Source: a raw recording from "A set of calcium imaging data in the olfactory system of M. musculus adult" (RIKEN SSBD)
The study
In vivo two-photon GCaMP imaging (Olympus FV1000) of the adult mouse olfactory system, from sensory neurons to mitral/tufted cells, comparing activity during nasal airflow and during odors at several dilutions.

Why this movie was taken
It is one recording of many in the collection, not chosen for what it shows, and may be uneventful. A living, tracheotomized mouse expresses GCaMP3 (brighter when calcium rises) in olfactory bulb mitral/tufted cells; that these are dendrites in glomeruli is inferred. Octylamine 1:100 (inferred from the file label) is given for 12 s; onset is not recorded and is inferred at about 55 s, so the end would be about 67 s. Artificial sniffing, one cycle per 0.6 s (inferred). Both panels show the same 171 x 32 µm strip, 0.66 µm per pixel. Top: fluorescence, lightly smoothed. Bottom: dF/F against the mean of 48-53 s, blurred by 4 µm: black no change, red to yellow to white increase, blue to cyan decrease. 270 frames, 0.103 s apart, each the mean of 3 scans, cover 48.0-75.8 s of an 81 s recording. No motion or bleaching correction; detector offset not subtracted.

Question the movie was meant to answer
Does mitral/tufted cell calcium change with the odor or the sniff cycle, and if so where and when?

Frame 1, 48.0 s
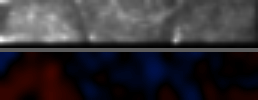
Mitral and tufted cells, the output neurons of the olfactory bulb, are being filmed here, probably where their apical dendrites branch into tufts inside glomeruli. In the mouse, each glomerulus collects axons from sensory neurons sharing one odorant receptor. Those axons release glutamate onto the tufts, while periglomerular and other local interneurons restrain both sides, so an odor can excite some glomeruli and suppress others. Airflow alone can also drive them, because many sensory neurons respond to pressure. The experiment asks whether octylamine, an amine, changes dendritic calcium, and whether calcium follows the 0.6 s artificial sniff; GCaMP3 is slow enough to blunt that rhythm.

The strip appears to cross three glomeruli, mottled neuropil territories separated by darker gaps that probably hold few labelled processes. The first is brightest, which may reflect more GCaMP3 or denser dendrites as much as higher resting calcium. Compact bright spots beside the gaps could be thick dendrites or parts of tufted cell bodies.

The odor is not expected for about 7 s, so this is baseline under sniffing. Calcium sits slightly above the reference in the brightest glomerulus and slightly below it in much of the middle one. Such small differences could be spontaneous or sniff-linked activity, noise or slight movement; one frame cannot tell.

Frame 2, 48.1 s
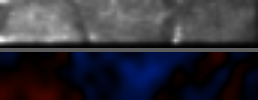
The mitral and tufted cells are still at baseline, with no event that stands out from the frame-to-frame flicker. Calcium in the middle glomerulus reads slightly further below its reference, over a somewhat wider area, while the small excess in the first glomerulus has shrunk toward one edge. The third remains a mixture of weak rises and falls.

The first two glomeruli keep the same sign in both frames, so part of that offset may be real, such as slow spontaneous drift in dendritic calcium or a slight shift in focus. It is not evidence of inhibition in the middle glomerulus, because the reference is an average over the following seconds. The interval also spans only about a sixth of a sniff, and GCaMP3 typically takes several hundred milliseconds to decay, so any link to airflow would need to recur over several cycles.

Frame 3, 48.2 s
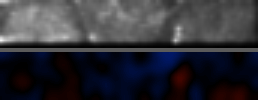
The mitral and tufted cells show no odor-sized response, but their calcium is not still. The small excess in the first glomerulus has gone over 0.2 s, from about 4% above reference to none, while the middle glomerulus is climbing back from about 7% below reference to 4% below. Averaged over a whole territory, changes of this size are roughly ten times the measurement noise, and the tissue has not moved by more than about a quarter of a micron. Photon noise or movement therefore explains the small patches within a glomerulus, but not the drift of each glomerulus as a whole. Weak activity under airflow, or spontaneous firing shared by tufts in one glomerulus, is more likely. The two territories are moving in opposite directions, which also argues against a common cause such as focus.

A small increase overlaps the compact bright process beside the gap between the second and third glomeruli. A thick dendrite or tufted cell could fire spontaneously on its own, but a bright, sharp-edged structure also gives a false rise when it shifts by a fraction of a micron. It does not count as an event unless it persists or recurs with the sniff.

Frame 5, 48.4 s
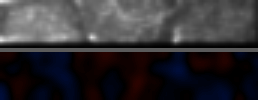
The mitral and tufted tufts of the middle glomerulus are gaining calcium together: their territory has gone from about 7% below reference to 2% above within 0.3 s, passing through a mixed state. That swing is well above the noise of a territory average, so it is probably real activity, although far smaller than a strong odor response would be. Tufts in one glomerulus share sensory input, so a weak airflow-driven rise would be expected to spread across the whole territory like this. It covers only half a sniff, and would have to recur about every 0.6 s to count as sniff-locked.

The rise over the bright process beside the second gap was gone within a frame or two, and its upper part now reads slightly low. A spike-driven calcium transient in a thick dendrite would normally outlast that in GCaMP3, so noise or a submicron shift explains it better. The third glomerulus stays close to its reference.

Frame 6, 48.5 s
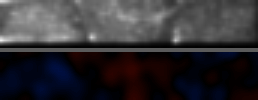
The tufts of the middle glomerulus have kept gaining calcium and now sit about 3% above reference, strongest near the centre. From trough to here the rise is about 10% over 0.4 s, smooth from frame to frame and far above the noise of a territory average, so it is very probably a real calcium change. Its speed and its spread across one territory fit airflow-driven input shared by tufts of the same glomerulus, though spontaneous activity could look the same in a single cycle.

The first glomerulus has meanwhile slid from about 4% above to 3% below reference. Opposite trends in neighbours could come from separate sensory inputs. A lateral shift is a poor explanation, because the tissue moved by only a fraction of a micron, but a small change in focus cannot be excluded yet. A dip below an average taken over the following seconds is not evidence of inhibition. The third glomerulus remains flat, which argues against a shift of the whole field. Almost one sniff has passed; a sniff-locked signal would have to turn down again and repeat.

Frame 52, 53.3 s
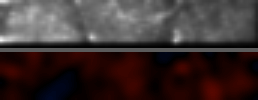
The mitral and tufted dendrites of the middle glomerulus are following the sniff before any odor is expected. Since 48.5 s their calcium has risen and fallen about every 0.6 s, by roughly 10% of baseline from trough to peak, in both the diffuse neuropil and the bright strands. The first glomerulus swings by a similar amount and at nearly the same phase, but less regularly, with an extra rise to about 14% above reference near 49.6 s. The third hardly follows the rhythm. Sensory neurons can respond to the pressure of moving air, so airflow alone probably drives the first two through their own axons.

In the latest cycle the first glomerulus dipped by about 9% and the middle by 5%, and both were above reference about 0.3 s later. Tissue movement is not a good explanation: the field shifts by only a fraction of a micron, with no 0.6 s rhythm, and a focus change should also have disturbed the third glomerulus. The same pattern appears before odor in repeat recordings of this field.

All three now sit slightly above reference, the third by about 5% after a slow climb, which is not an odor response. Because the first two swing together, my earlier suggestion that opposite trends reflect separate sensory inputs looks weaker.

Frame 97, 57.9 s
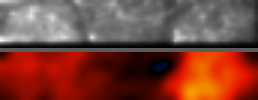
The mitral and tufted dendrites have answered the octylamine in sequence, glomerulus by glomerulus. At about 55.4 s the first and middle rose together. The first reached about 50% above reference within 0.3 s and then kept pulsing with the sniff, between about 20% and 55%, until 57.4 s. The middle peaked at about 26%, gave a smaller second pulse one sniff later, and was back near reference by 56.5 s. The third dipped by about 5% at 56.4-56.6 s, began to rise only at about 57.2 s, and now stands about 40% above reference and climbing.

Octylamine probably activates sensory neurons feeding all three, whose glutamate depolarizes the dendrites and lets calcium in. The middle's brief response suggests early excitation cut short, perhaps by feedback from local interneurons, although a pressure pulse from the valve could add to the first rise. The third's late onset could mean lower receptor sensitivity, slower odor build-up at those sensory neurons, or early inhibition that then gives way. Movement cannot explain a different time course in each territory.

Over the last sniff-length interval the first fell from about 40% to 20% while the third climbed, so part of the contrast reflects the sniff cycle in the first and part the late recruitment of the third. The small dip in the middle's bright strand near the second gap is weak here, but it recurs in most repeat recordings, so mild suppression there is possible.

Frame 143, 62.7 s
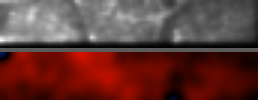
The third glomerulus has given the largest response so far and lost most of it although octylamine should still be flowing. Its calcium reached about twice baseline (about 100% above reference) near 58.9 s, held until 59.5 s, halved by about 60.8 s and is now only 10-20% above reference. The fall came in steps at the sniff period, each pulse peaking lower than the last. Sensory neuron adaptation could weaken the drive; so could GABA and dopamine from local interneurons, which in other work reduce transmitter release from sensory axons (PMC7304284). The movie cannot separate these. The first glomerulus is also weaker, pulsing up to about 35% until 60.4 s and then mostly below 20%.

The middle recovered as the third peaked and declined: it rose from about 58.4 s, passed 20% by 60 s and briefly reached 33% near 62.0 s. Its diffuse neuropil rose at least as much as its bright strand, so a strand coming into focus does not explain the rise; a slow second response does.

The glomeruli now pulse at different moments of the sniff. The third peaks about 0.2 s after the first, in this and in repeat recordings. From about 60.3 s the middle peaks close to the third and nearly half a sniff away from the first, although before the odor it peaked with the first. Octylamine has therefore probably changed when in the sniff the middle's dendrites are driven.

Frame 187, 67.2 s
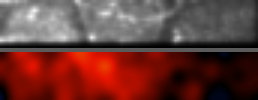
The middle glomerulus has become the most regularly sniff-driven of the three, while the third has faded to within a few percent of reference before the expected end of octylamine. Because the third had already weakened by 62.7 s, adaptation or presynaptic inhibition during the odor still fits better than odor removal alone.

Since 62.7 s the middle's dendrites have pulsed about every 0.6 s, commonly from near 5-10% up to 20-30% above reference, nearly twice the pre-odor swing. The first glomerulus keeps a weaker, less regular rhythm that peaks roughly a quarter second away, close to half a cycle. The latest cycle shows it: the middle starts high while the first is near reference; the first climbs to about 23% over 0.3 s as the middle falls to about 6%, and the middle is back at about 24% within 0.2 s as the first declines. Before odor the two peaked together, and the first has kept its phase, so it is the middle that has shifted. In other work mitral and tufted cells lock to different phases of the sniff (PMC7378796).

A rhythmic focus shift is an unlikely source. Diffuse neuropil and bright strand rise and fall together, the field shows no matching displacement, and the rhythm recurs over the whole interval with the same phase relation in repeat recordings. The middle's pulses are no stronger than around 62 s, so this is a sustained response rather than a new late one.

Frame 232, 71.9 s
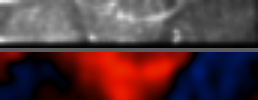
The middle glomerulus has produced its largest response just after octylamine should have ended. Its calcium climbed from about 67.2 s, passed 60% above reference by 67.9 s, peaked near 65% at 68.5 s, and has since eased to about 30%. The first faded to a few percent above reference over the same second, and the third slipped from just above to about 6-7% below.

This rise follows the abrupt rise at 55.4 s by about 12 s, the odor's duration, and repeat recordings keep that interval even when both come earlier or later, so it is tied to the end of the stimulus. An off-response is plausible, perhaps through release from inhibition, falling amine concentration or a change in airflow at the valve. Odor-offset responses are known in other cells around glomeruli (PMC3578271). The decline rides on sniff pulses of roughly 10-15%, so the dendrites are still being driven rather than merely clearing calcium.

The raised area stops along the second gap and includes diffuse neuropil as well as the curved strand, as expected for tufts sharing one input. Slow drift in the field is only a fraction of a micron, too little to explain a change this large and this local.

The third glomerulus has stayed flat at its lower level for about 3 s. The drop came with the middle's rise, in repeat recordings too, and so fits post-odor suppression better than gradual bleaching; less light returning as blood volume changes is another possibility.

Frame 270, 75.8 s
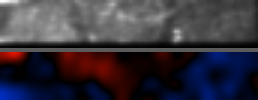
The middle glomerulus has lost most of its late calcium signal, about 9 s after octylamine should have ended. Its sniff pulses still peaked at about 37% above reference near 72.1 s, 24% near 73.9 s and 10% near 75.2 s. A decline over several seconds, much slower than the fall within each sniff, means the drive itself has been fading rather than GCaMP3 simply letting go of calcium. Diffuse neuropil and curved strand dimmed together, which fits that better than one-way focus drift, though it does not identify the drive.

Airflow still paces these dendrites. The pulses recur about every 0.6 s through this interval, roughly 14% from trough to peak, including the last dip at 75.4-75.5 s and small rise at 75.7 s. They keep the timing the middle took up during the odor instead of returning to its pre-odor phase, and the tissue shows no matching displacement, so sniff locking is well supported here.

The third glomerulus is still about 7% low and flat. Bleaching should have kept lowering it, so lasting suppression or a lasting change in focus or blood volume is more likely. The first is near reference, apart from a high upper edge paired with a low lower edge, which suggests a small displacement. Overall, the first and third respond during the odor, and the middle responds briefly at onset, moderately during it and most strongly after it ends.

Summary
Sensory axons excite mitral and tufted dendrites in each glomerulus, while local interneurons restrain both. Before odor, the first and middle of three probable glomeruli already pulsed with the 0.6 s sniff, nearly in phase and by about 10% of baseline; the third hardly did. At about 55.4 s the first rose to roughly 50% above reference and pulsed there for 2 s, while the middle rose to about 26% and fell back by 56.5 s. The third dipped slightly, rose from about 57.2 s to twice baseline near 58.9 s, and faded to 10-20% by 62.7 s with the odor probably still present, consistent with adaptation or presynaptic inhibition. The middle recovered from about 58.4 s and kept pulsing, up to 20-30%. From about 67.2 s it climbed to its highest level, about 65% near 68.5 s, and declined to near baseline by 75 s, still pulsing with the sniff. The third ended flat, about 7% low; bleaching is an unlikely cause because it dropped as the middle rose.

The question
Yes to both, with limits. Calcium changes with the odor period in a glomerulus-specific order: first and middle at onset, third about 2 s later, middle again at the end. Three repeat recordings of this field give the same sequence, and the middle's two abrupt rises are 12.0-12.2 s apart in all four, matching the odor duration. Onset was not recorded and no odorless control is available, so valve or pressure effects remain possible. Calcium also follows the sniff. The rhythm is present before, during and after odor in the middle glomerulus, without matching displacement of the tissue. The first keeps its phase, whereas the middle moves from peaking with the first before odor to peaking nearly half a cycle away from about 60 s on; the third peaks about 0.2 s after the first. A focus or breathing artefact would not be expected to shift one glomerulus and not its neighbour. Phase relative to inhalation is unknown because airflow was not recorded here.

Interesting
1. The middle glomerulus responds more strongly after the expected odor end than during it. Release from inhibition, a change in airflow or falling amine concentration could explain this. I am confident of the rise and its link to the stimulus end, not its cause. Record the valve and odor concentration, vary pulse length, and block GABA receptors.

2. Octylamine appears to change when in the sniff the middle glomerulus is active, and the new phase outlasts the odor. Airflow-driven input replaced by odor-driven input, or inhibition timed by its neighbours, could do this. I am confident of the shift and unsure of the mechanism. Record nasal pressure, compare odorless air, and image sensory axon calcium alongside.

3. The third glomerulus starts late, peaks highest and fades while the middle is recovering, so neighbors may differ in receptor affinity, adaptation or lateral inhibition. The timing is secure and repeats; interaction between them is a guess. Image sensory axons and dendrites together, then silence one glomerulus's input. A calcium-insensitive marker would test whether the third's low final level is true suppression.

